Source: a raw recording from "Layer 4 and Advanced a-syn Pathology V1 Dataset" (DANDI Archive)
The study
Alpha-synuclein preformed fibrils, which seed Lewy-like aggregates, were injected into mouse primary visual cortex (V1), and neuronal calcium was later imaged in vivo. The collection covers layer 4 at 3-6 months after injection and, in Thy1-jRGECO1a mice, an advanced stage at 11-13 months.

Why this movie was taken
It is one of many runs and was not chosen for its content. It shows live mouse 1226 at 13 months; the file does not say whether it received fibrils or was a control. The run is labelled DG, read as drifting gratings; stimulus times are not stored. Two-photon imaging shows jRGECO1a, a red calcium indicator in excitatory neurons that brightens when they fire and does not label aggregates. Left: fluorescence at fixed contrast. Right: dF/F of the same field against each pixel's 30th percentile in this clip, black 0% to white +26%; fine speckle is noise and embossed edges are tissue motion. Raw imaging was 10 Hz; four frames are averaged per movie frame (0.4 s), with smoothing in time and space and rigid alignment. The clip is 59.6 s from a longer run (raw frames 238-837 of 1500), with bleaching uncorrected. Spatial scale is not recorded; orientation may be rotated or mirrored.

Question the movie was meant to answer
How does calcium activity of V1 excitatory neurons vary across the field and over time during a visual stimulation run at this late stage?

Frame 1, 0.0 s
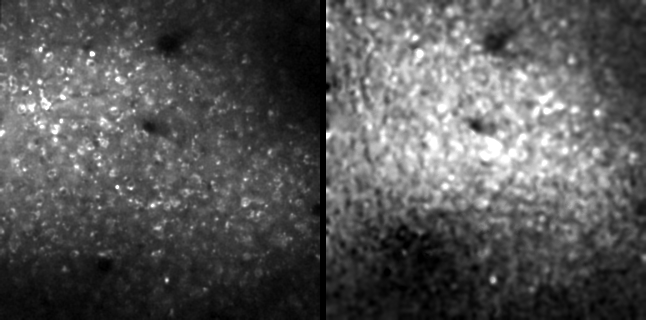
This is a sheet of living mouse V1 in which excitatory neurons carry jRGECO1a. When a neuron spikes, calcium enters through voltage-gated channels, binds the sensor and brightens it; pumps and buffers then clear the calcium, and in Thy1-jRGECO1a mice the somatic signal halves within 110-180 ms after a response [PMC6181368]. Many somata appear as rings because a nuclear export signal keeps the indicator out of the nucleus. The compact bright spots are probably lysosomal indicator deposits, which these mice accumulate whereas filled nuclei were not seen in them [PMC6181368], so resting brightness is not a measure of firing. The haze between somata is neuropil, the dendrites and axons of many cells, and the dark gaps are probably blood vessels. Drifting gratings normally drive neurons tuned to their orientation and direction, so the run tests who responds, where and how reliably, at an age when seeded pathology, if present, would be advanced.

The clip opens with signal above reference in neuropil through the centre of the field, and a cluster of somata beside the central vessel exceeds it by about 10 percentage points, while tissue farther below sits lower. The cluster could be firing. The broad pattern could reflect shared visual drive or arousal, but unbleached indicator or a focus difference would also raise early dF/F, and one frame cannot separate them. Stimulus timing is unknown, and aggregates are not visible.

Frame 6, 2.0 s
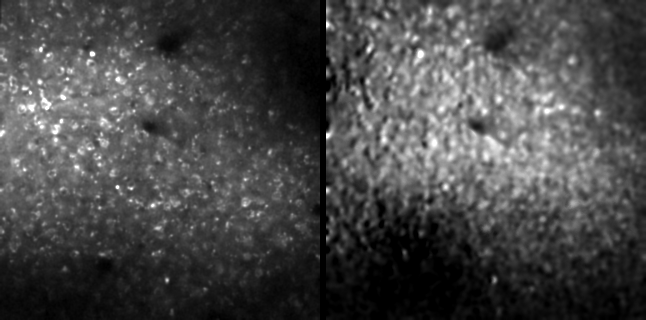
The neurons clustered beside the central vessel come down from what was probably a burst of firing. Their signal drops from about 30% to 22% above reference within 0.8 s and then levels off, while the surrounding neuropil loses about 3 points over the same time. The cluster's lead over neuropil is halved, not lost: it still stands about 5 points above at 2.0 s. That pace fits spiking having slowed, with calcium cleared and released by jRGECO1a, and it is too fast for bleaching. Only the falling side is on record, part of the fall is shared with the whole field, and drops of similar size appear elsewhere in the sheet at other moments, so the burst is likely but modest. Somata on the far side of the vessel also dim in the first second, then hold about 10-11 points above their neighbours.

The neuropil falls more slowly and remains elevated across the centre, perhaps from continuing shared input, although unbleached indicator could also hold it up. The low-signal tissue below darkens too, while embossed edges strengthen around cells at one side; a small tissue or focus shift may therefore contribute, and this need not be suppression. Whether a grating ended here cannot be told.

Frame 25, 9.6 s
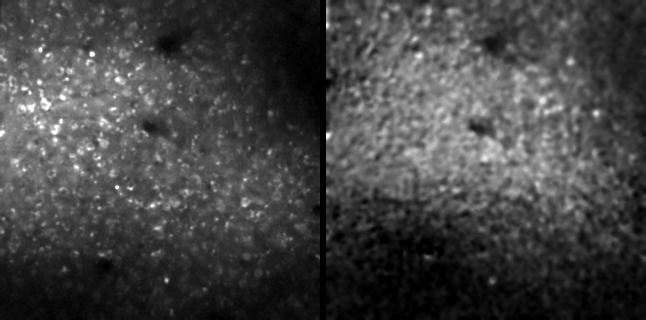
The network shows no new burst, but its broad signal is not simply settling. Neuropil sags by 6.4 s, recovers at about 7.2 s, sags again at 8.0 s and by 8.8-9.2 s is back near its level of 4-5 s, before slipping at 9.6 s. These swings are 1-2 points, larger than the net loss of about 1 point across the interval, and the lower tissue shares them. Bleaching cannot reverse, so it explains at most the slow part. Shared synaptic drive, arousal or blood volume could move many neurons together; so could small changes of depth, and the rise at 7.2 s coincides with sharp paired edges that mark tissue movement.

A small group of somata on the far side of the central vessel stays above its neighbours throughout, by a nearly constant 10-12 points. Such steadiness outlasts any single transient and rides unchanged through the neuropil swings, so a baseline offset fits it better than bursts of spiking, although steady firing is not excluded. No clear grating response can be identified here.

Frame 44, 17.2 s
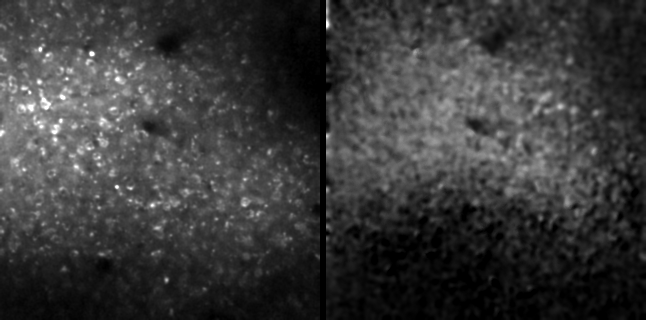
The broad signal swings twice more, each time in neuropil and somata alike. It rises by about 1.5 points to 12.8 s and sinks by 14.0 s; it then climbs about 3 points to 15.6-16.0 s across the centre and, more weakly, in the lower tissue, and is gone by 17.2 s. Shared synaptic input that modestly excites many neurons, followed by calcium clearance, would give such a swing, and bleaching cannot reverse itself. But the fine structure of the tissue changes during 14.8-16.4 s, as it would if a slightly different depth came into view, so a brief focus shift may supply much of the second rise.

The far-side somata brighten with their surroundings and not beyond them. Their lead over neighbouring neuropil drifts from about 12 points at 10 s to 6-8 points at 15-17 s, with no separate burst at 16 s. Their dimming and recovery are therefore those of the neuropil around them, which leaves a slowly fading offset as likely as firing. The paired edges around somata at 10.8-13.6 s show tissue movement, perhaps from the animal moving, so the apparent hot spots then are not firing. Without stimulus times, neither rise can be assigned to a grating.

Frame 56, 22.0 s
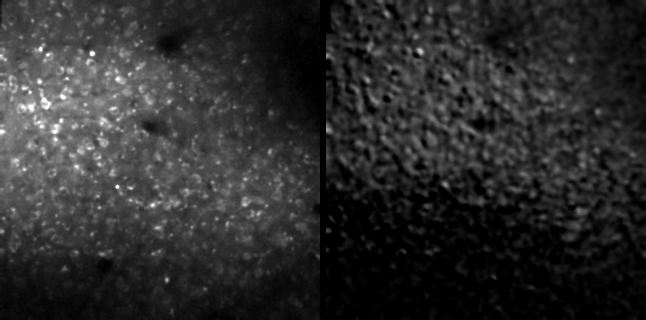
The central neuropil has another short upswing and then loses signal faster than at any time since the opening. It peaks at 18.0 s, with a weaker lift in the lower tissue and a few far-side somata, then falls about 8 points by 22.0 s. Bleaching had taken far longer to remove that much, so it cannot explain the step. Reduced shared drive could, but no compact group of neurons switches off; the fall spans somata and neuropil alike, which fits a change in depth or blood volume at least as well.

The lower tissue departs briefly from this decline: at 19.6-20.0 s its neuropil and a compact spot brighten and its fine structure sharpens while the centre keeps falling, as tissue returning toward focus would. At the edge of the far-side group one soma flares from about 18% to 29% at 20.4 s and is back by 21.2 s, a pace that suits a short burst of spikes, though it too coincides with movement. Paired edges appear around somata and along the vessel through the upswing, and the very bright compact cell with a dark partner is displaced rather than firing. The other far-side somata now lead their surroundings by only about 4 points.

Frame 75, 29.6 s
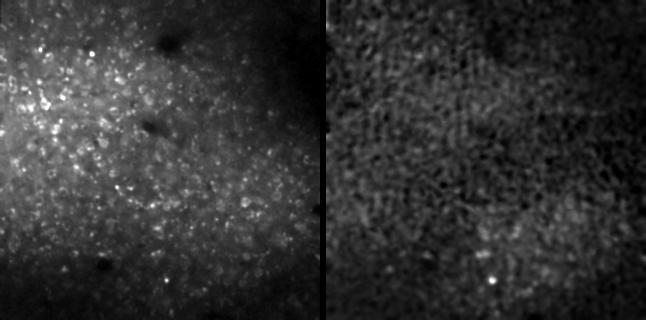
The tissue first holds nearly still and then shifts its raised signal from centre to lower tissue. From 22.4 to 27 s the central neuropil changes by less than 1 point, so bleaching is slow here and the earlier step was something else. The lower tissue lifts weakly at 25.6-26.4 s and sinks by 27.2 s. At 28.4-28.8 s the tissue moves, central neuropil brightens by about 3 points and paired edges surround somata. By 29.6 s the centre has fallen back and several lower somata, a compact spot and the neuropil around them stand out.

Local spiking on shared input could do this, and in other mice running increases the visual responses of V1 pyramidal neurons [PMC5030095], so movement and firing could share a cause. A change of depth or tilt is the more likely main cause. One region rises as another falls just after movement; the centre's fine structure blurs as it brightens, whereas the lower tissue sharpens as it brightens, at 26 s and again now. In another mouse of this dataset, whose neuropil swings regularly, fine contrast falls when the neuropil brightens. The compact spot could be a firing cell or a deposit entering focus, and the earlier low signal here need not have meant silence.

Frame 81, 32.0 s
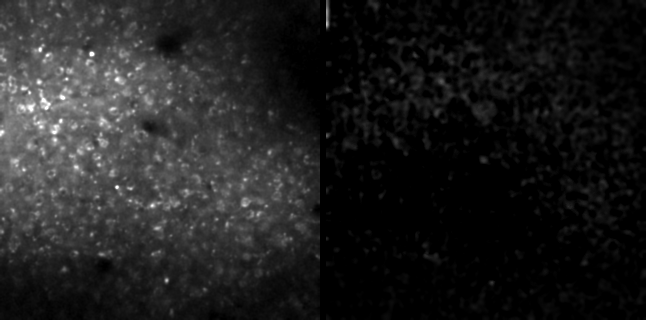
The raised signal in the lower tissue lasts only briefly: its neuropil and few bright somata peak around 30.0-30.4 s, then lose most of their signal by 31.2 s. Neurons that stop spiking and clear their calcium could dim this fast, and the compact spot's parallel fall could be a firing cell recovering.

Calcium clearance alone explains the wider pattern less well. The lower tissue is at its sharpest at 30.0-30.4 s and loses that fine detail as it dims, which points to structures entering and leaving focus. The neuropil below the central vessel drops first, from 30.4 s, while the lower tissue is still elevated; the low-signal zone then widens until most of the field sits at or below its reference level at 32.0 s. Paired edges around somata at 30.4-30.8 s show the tissue moving as this begins. A tilt or depth change sweeping cells through focus fits best, although true local firing may be mixed in. The central vessel does not widen measurably, so dilation in this plane is not evident, but blood volume above it could still absorb light. Black here therefore does not mean silenced neurons.

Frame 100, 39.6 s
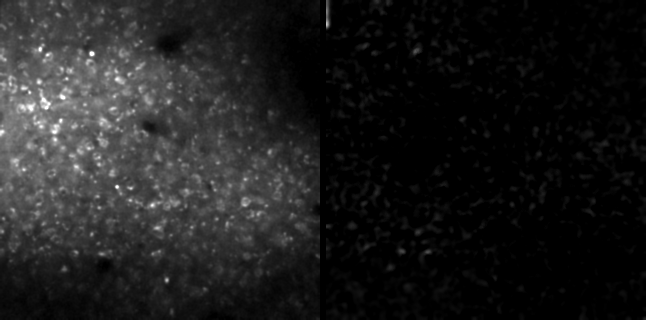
The lower tissue brightens again, twice, on top of a weak and short-lived recovery of the whole field. Neuropil climbs back from its low at 32.0-32.4 s, so that low was reversible and not bleaching. At 34.4-34.8 s a lower band and several compact spots stand out strongly while the centre gains only about 1.5 points over its recovering level; the signal then evens out, and at 38.4 s it is restricted to a lower band before nearly all of it slips to or below reference by 39.6 s.

The lower rises now fall near 26, 30, 34.8 and 38.4 s. Those gaps, 4.0, 4.8 and 3.6 s, are too few and uneven to show a stimulus rhythm; in another mouse of this dataset a run with the same label makes neuropil across the whole field swing by about 4% every 4.0 s, and nothing so regular or widespread is seen here. At each of these rises the lower tissue also sharpens, which favours a returning focal plane over local spiking. The compact spots do not move in lockstep: the brightest at 34.4 s fades by 37.2 s, while a neighbouring pair stays visible and is clear at 38.4 s. Cell-specific firing would explain that, but so would structures at different depths crossing focus.

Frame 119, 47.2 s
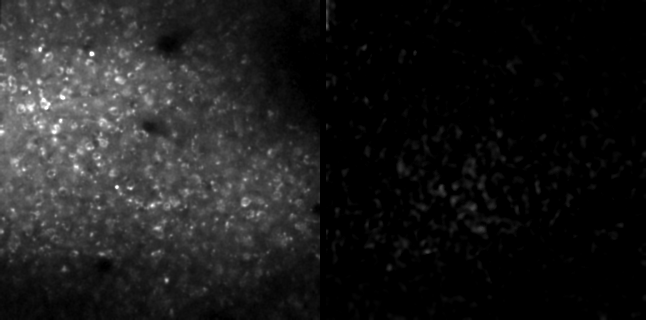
The network reaches the quietest stretch so far, and one soma beside the lower vessel stands out from it. That soma rises by about 5 points over its neuropil at 40.0 s, holds until about 42.0 s and is back by 42.8 s, brightening clearly in raw fluorescence too. It stays up while the lower neuropil around it rises and falls, and the tissue's fine structure hardly changes, so a two-second train of spikes is its best explanation, though a small depth change at that one cell cannot be excluded. Its neighbour in the compact pair remains faintly raised throughout, more like a steady offset.

Otherwise field-average changes stay within about 1 point. A band of lower neuropil lifts at 40.4-40.8 s, and by 42.0 s it has dimmed while the tissue above looks slightly raised. After a dim spell at 43.2 s, neuropil below the central vessel rises weakly at 44.8 s, is nearly gone at 46.0 s and partly returns as a smaller patch by 47.2 s. A soma-sized spot within that patch exceeds its surroundings by only about 3 points at 43.2-43.6 s and not at all at 47.2 s, so it is not a convincing firing cell. Weak shared input or slight refocusing could produce these flickers, and none approaches the opening signal.

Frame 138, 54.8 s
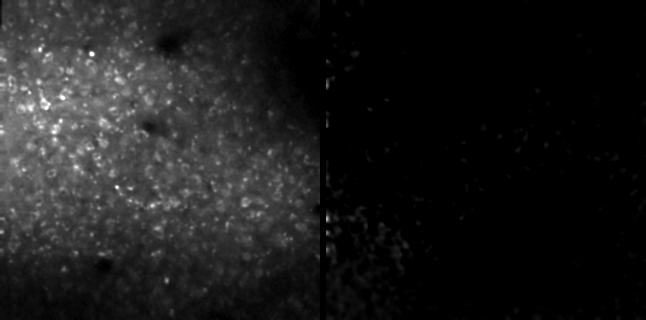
The tissue goes through one more rise and fall, and this time brain movement is plain. At 48.4 s somata and neuropil brighten slightly almost everywhere, with paired edges around many cells. By 49.6 s the centre has fallen back while neuropil beside the lower vessel stays raised. At 50.0-50.4 s fine detail blurs across the whole field, as somata leaving focus would make it, and the raised zone spreads across the lower vessel; by 51.2 s it lies mostly beyond that vessel, and by 52.4 s nearly the whole field is at or below reference as part of the detail returns. In other mice, axial shifts of several microns during behaviour alter fluorescence in just this way [PMC7318612].

A smaller neuropil patch returns beside the lower vessel at 53.6 s and weakens by 54.8 s. Retinotopically local drive could lift such patches, but none holds a clear group of firing somata. Two compact spots stand out at 51.2 s, yet the one beside the lower vessel does not at 49.6 s despite raised neuropil around it, so cell-specific firing remains possible. Changing tilt or depth, perhaps with blood-volume changes, explains the shifting position and the collective drop better.

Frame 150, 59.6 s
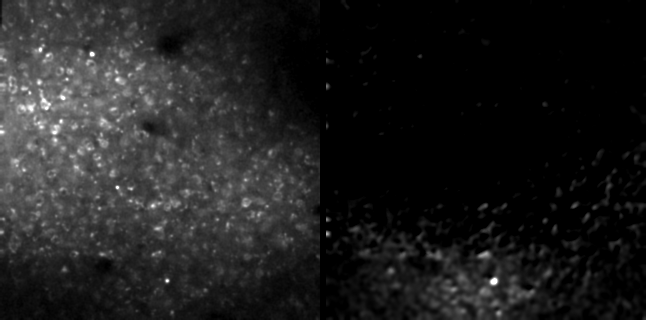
The neurons and neuropil of the lower tissue end the clip with a sustained rise in signal, while tissue above stays at or below reference. The whole field is lowest at 55.6-56.0 s, when the lower tissue is also at its most blurred, and it begins to recover by 56.4 s. At 57.2 s a compact spot in the lower tissue brightens ahead of most of its neuropil; by 58.0-58.8 s the surrounding neuropil and a few other soma-sized spots have joined it, and they hold to 59.6 s. Repeated spiking on local input could maintain such a plateau.

A lasting tilt or depth change fits better: the lower tissue sharpens steadily as it brightens, slanted edges extend around cells to one side, and the compact spot more than doubles in raw peak while growing rounder and tighter, as a structure entering focus would. Its early lead leaves firing possible, but nothing requires it.

Against the dark tissue above, one soma-sized spot among the far-side cells flashes by about 10 points over its surroundings at 56.8-57.6 s and has largely faded by 58.8 s. A short burst of spikes would look like this, though movement at the same time keeps it a candidate. None of these regional swings can be assigned to gratings or synuclein pathology.

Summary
In this sheet of mouse V1, spiking excitatory neurons admit calcium, which jRGECO1a reports; pumps and buffers then clear it. At 0.0 s a cluster of somata beside the central vessel exceeds raised neuropil by about 10 points, and half of that lead is gone by 0.8 s, probably the end of a modest burst; the rest persists for seconds. Somata beyond the vessel stay 10-12 points above their neighbours for 12 s and then fade gradually, with no separate bursts as a group, so a slow offset explains them as well as firing. The best later single-cell candidates are a soma beside the lower vessel at 40-42 s and, less surely, far-side spots at 20.4 and 57.2 s.

Most of the signal is broad. The field loses about 20% over the minute, and this mouse's spontaneous run loses a similar amount, which fits bleaching or drift, although steps at 18-22 s and rebounds need another cause. The lower tissue brightens near 26, 30, 34.8, 38.4 and 51 s and from 57.2 s to the end, usually sharpening as it does; field lows at 32.0-32.4, 52.4-52.8 and 55.6-56.0 s accompany or follow movement or blur. Changing tilt or depth, perhaps with blood volume, explains this better than spiking alone.

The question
The movie answers this only in small part. Calcium signal varies across the field, but the local events that look like firing are few: the opening cluster and single somata. The contrast between a dim centre and raised lower tissue (29.6 and 59.6 s) is clear as signal but not as firing, because focus changes with it. Another mouse's run with the same label shows neuropil across the field swinging about 4% every 4.0 s; here a 4.0 s component is no larger than in this mouse's spontaneous run. Without stimulus times, that does not prove that gratings failed to drive these neurons, and no tuning or reliability can be assigned. With one mouse of unstated treatment and no aggregate label, nothing can be attributed to synuclein, and dark late frames do not show silenced neurons.

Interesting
1. A compact spot in the lower tissue is raised at 0.0 s, dim at 17.2 and 47.2 s, and strong at 30.0 and 59.6 s. It follows the neuropil around it and tightens when brightest at the end, so an indicator deposit or cell crossing focus is likelier than repeated firing. Confidence in a focus contribution is fairly high; in firing, low. Unaveraged 10 Hz traces, a z-stack and a calcium-insensitive marker would separate these.

2. One soma beside the lower vessel switches on at 40.0 s and off by 42.8 s while the tissue is steady. Confidence in a real calcium event is moderate; in a visual cause, low. Repeated gratings with logged times would test whether it returns.

3. Central and lower tissue mostly rise and fall together for the first 40 s, yet part company just after movement at 28.8-30.0 s and at the end. Arousal could move the brain, alter blood volume and change firing together; in other mice, running and gratings alter even calcium-insensitive GFP signals by blood occlusion [PMC12119086]. Confidence in a mechanical contribution is fairly high; in arousal, low. Tracking running, pupil, vessel diameter and axial position would test it.

